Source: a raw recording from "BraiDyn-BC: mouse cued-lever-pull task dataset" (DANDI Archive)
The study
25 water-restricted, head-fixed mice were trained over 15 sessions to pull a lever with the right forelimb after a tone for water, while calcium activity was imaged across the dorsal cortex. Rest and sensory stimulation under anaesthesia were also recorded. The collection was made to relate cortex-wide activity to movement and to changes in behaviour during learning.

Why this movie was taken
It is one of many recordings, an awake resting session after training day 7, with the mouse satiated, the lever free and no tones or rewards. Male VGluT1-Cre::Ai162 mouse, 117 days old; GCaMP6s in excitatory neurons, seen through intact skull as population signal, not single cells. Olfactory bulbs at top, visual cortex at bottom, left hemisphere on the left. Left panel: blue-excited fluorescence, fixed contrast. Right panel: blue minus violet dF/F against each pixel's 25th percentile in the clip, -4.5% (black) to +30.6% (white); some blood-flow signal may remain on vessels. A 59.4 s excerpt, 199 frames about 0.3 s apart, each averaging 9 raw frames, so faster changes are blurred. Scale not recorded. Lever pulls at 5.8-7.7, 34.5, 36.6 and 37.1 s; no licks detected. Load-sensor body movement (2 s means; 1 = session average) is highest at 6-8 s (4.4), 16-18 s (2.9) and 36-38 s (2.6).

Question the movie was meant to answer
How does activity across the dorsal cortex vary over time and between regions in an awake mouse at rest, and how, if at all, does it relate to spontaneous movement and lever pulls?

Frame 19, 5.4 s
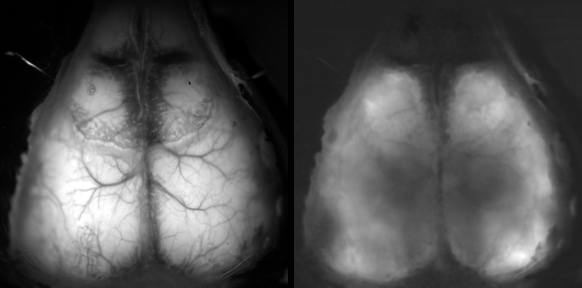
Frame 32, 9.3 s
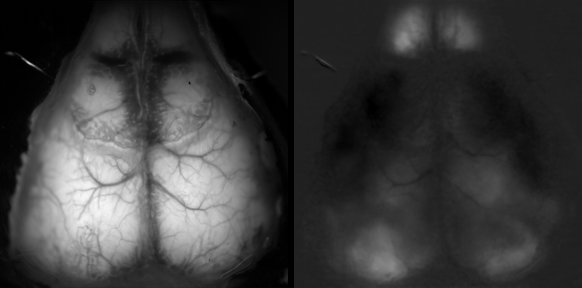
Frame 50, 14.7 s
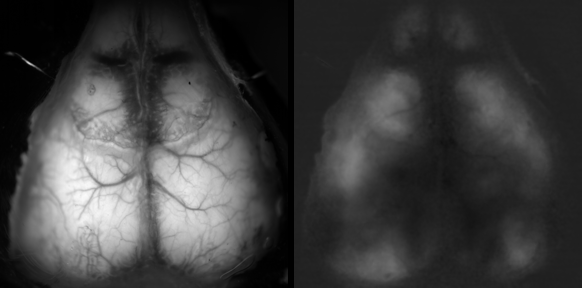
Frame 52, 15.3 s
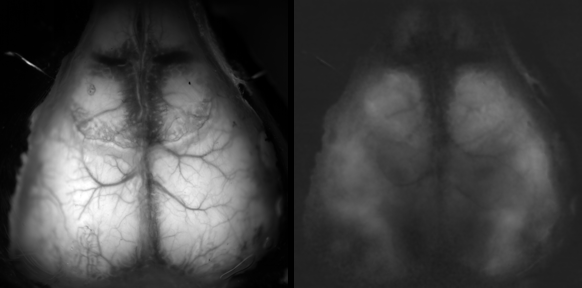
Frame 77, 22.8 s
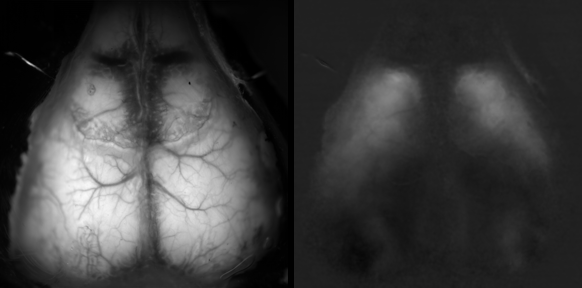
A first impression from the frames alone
Bursts may come in two kinds: central cores spared or central cores recruited. Seen: at 23.7, 27.0, 40.2 and 46.5 s two compact, mirror-symmetric cores stay much dimmer than the active cortex around them, with fairly sharp edges. At 1.5, 28.8, 31.5 and late in the 55.5 s burst the same territory joins far more evenly. These cores lie where activity appears around movement (8.4, 16.8, 37.2 s). Inference: one burst type may actively exclude the limb and trunk representation, perhaps because that thalamocortical loop is held silent in stillness, while the other is a global drive. The notes mention weak central recruitment but treat bursts as one class.

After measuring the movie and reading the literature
Limb cortex often joins resting bursts only weakly
In one resting mouse, a paired cortical patch that brightens during movement, probably hindlimb and trunk touch cortex, joined 16 of 23 brief cortical bursts only weakly and others more fully, without clear evidence for two separate kinds of burst or for active silencing.

What could not be tested comes first: what sets core recruitment, the mechanism, the atlas identity of the cores, and whether a longer session would show two groups.

The dark cores are seen. At 23.7, 27.0, 40.2 and 46.5 s two mirror-symmetric patches stay near 4% while the surrounding cortex reaches 16-26%; at 1.5, 28.8, 29.4 and 31.5 s they reach 9-16%. The hole is present in uncorrected blue fluorescence. Among 23 bursts that began with a resting core, 16 have a core rise below 0.4 of the frontal-lateral rise and five reach 0.64-0.94. Four bursts at 34-39 s look excluded only because the core was decaying after movement.

The interpretation is not supported. None of the 23 main-movie bursts lowered a resting core, though one rise was only 0.06% and only seven exceed the 95th percentile of background changes. Elsewhere 4 of 27 resting-core bursts showed small falls, within noise. The strongest joining came in stillness, and joining did not follow load-sensor movement. One Gaussian is slightly preferred over two with five disc placements, but simulations find two modest groups in only 23-63% of cases at separations up to 0.5, so two kinds remain possible.

The best account is a largely separate movement-related module. It appears as its own component at 3, 4, 6 and 8 components, is brighter near pulls in 6 of 6 movies and follows movement in 6 of 6. Against a core-specific link, frontal-lateral cortex also follows movement in 4 of 6 movies. The core tends to join when visual cortex does (rho 0.46), and the hole and movement-patch centres differ by about 20 px.

Generality is narrow: 27 of 41 eligible bursts are spared in this mouse, 1 of 9 in three others. Strong joining near pulls, 14 of 25 against 0 of 33 away, is confounded with mouse and session.

Processing could matter. Averaging nine raw frames cannot separate failure to join from a lag under 0.3 s and may merge events. The 25th-percentile baseline shifts levels, but rises are taken from the preburst frame. The excerpt lasts 59.4 s and may not represent the session. Violet subtraction did not make the hole; light spread may supply part of the small core rise.

The passages read in the source paper do not describe this. PMC10592480, opened, reports the same regional division between rest and locomotion. Only the burst-by-burst range of limb recruitment was not found in print.

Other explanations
1) Active exclusion or silencing in stillness, about 7%. AGAINST: from a resting core, 0 of 23 main-movie bursts show a fall (range +0.06 to +18.3%); strongest recruitment (28.8-29.4 s) is in stillness. FOR or undecided: 3 of 11 in rec_16130908 and 1 of 7 in rec_16130899 show falls (-0.2 to -1.8%), inside the quiet-frame SD of 3.4% measured in the main movie; one main burst turns slightly negative with a 5-px disc. Only 7 of 23 main rises exceed the 95th percentile (7.6%) of non-burst changes, so many rises are individually indistinguishable from background (median 5.6% against 0.6%). Withheld input and weak inhibition are not separated by calcium imaging.
2) Two discrete kinds by core recruitment, about 18%. FOR: likelihood-ratio p 0.05-0.08 with discs on the cores, gaps in the ratios. AGAINST: BIC and Silverman; the two highest bursts are 0.6 s apart. Undecided for lack of power.
3) Haemoglobin or correction artefact, about 3%. AGAINST: same hole in blue-only; same pixels reach 11-18% elsewhere. Violet not available.
4) Falling signal after movement: explains 4 of 27 bursts (34-39 s), not the named ones (preburst core -2.7 to 0.4%).
5) Light spread gives part of the small core rise: possible. Raw rise falls from about 5,200 to 135 counts within 42 px beyond the frontal edge, against 1,200-1,700 in the cores, which are encircled.
6) Drowsiness, slow waves or transgenic interictal-like events drive the bursts: not tested here; would bear on the bursts' origin. The source paper says no aberrant events were seen.

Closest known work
Nearest, opened: PMC10592480 (Thy1-jRGECO1a, awake on a wheel, five mice). SAME: quiet-rest fluctuations strongest in anterior lateral frontal, lateral somatosensory and visual cortex, bilaterally symmetric, with front and back less synchronised; hindpaw and forepaw areas engaged by locomotion; resting fluctuations and behaviour signals overlaid. DIFFERENT: windowed statistics and locomotion against rest; the passages read do not give the limb-core share of each burst. LEFT AS NEW: only the burst-by-burst range of core recruitment at rest, in one mouse.
Opened: PMC5401891 (voltage imaging, anaesthesia to awakening): global events in three propagation motifs; no limb-core sparing in passages read. Opened: PMC5604087: interictal-like events, antero-lateral, bilateral, >10% dF/F; 0.3 s frames cannot test their brief width; Ai162 not found in passages read.
Not opened (abstracts only): PMC7026117 and PMC5328594, limb/barrel and cortex-wide spontaneous motifs. PMC6608481 was not accessible.

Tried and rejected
Bimodality by BIC, Silverman and likelihood ratio, four alternative discs and power simulation: no clear bimodality, power poor. The first positive control used well-separated groups (15 and 6 bursts, centres 0.2 and 0.85), so its detection overstated sensitivity. Map clustering: k=2 splits on visual cortex, not cores. Core ratio against movement, time since movement and olfactory-bulb signal: none significant. Ratio against visual rise: rho 0.46, p=0.02 over 25 bursts, so the core does tend to join bursts that include visual cortex; not independent of the four decaying-core bursts and not corrected for several tests. Ratio against preburst core: rho -0.45, p=0.02, partly decay and shared terms. Core specificity of movement coupling: not general.

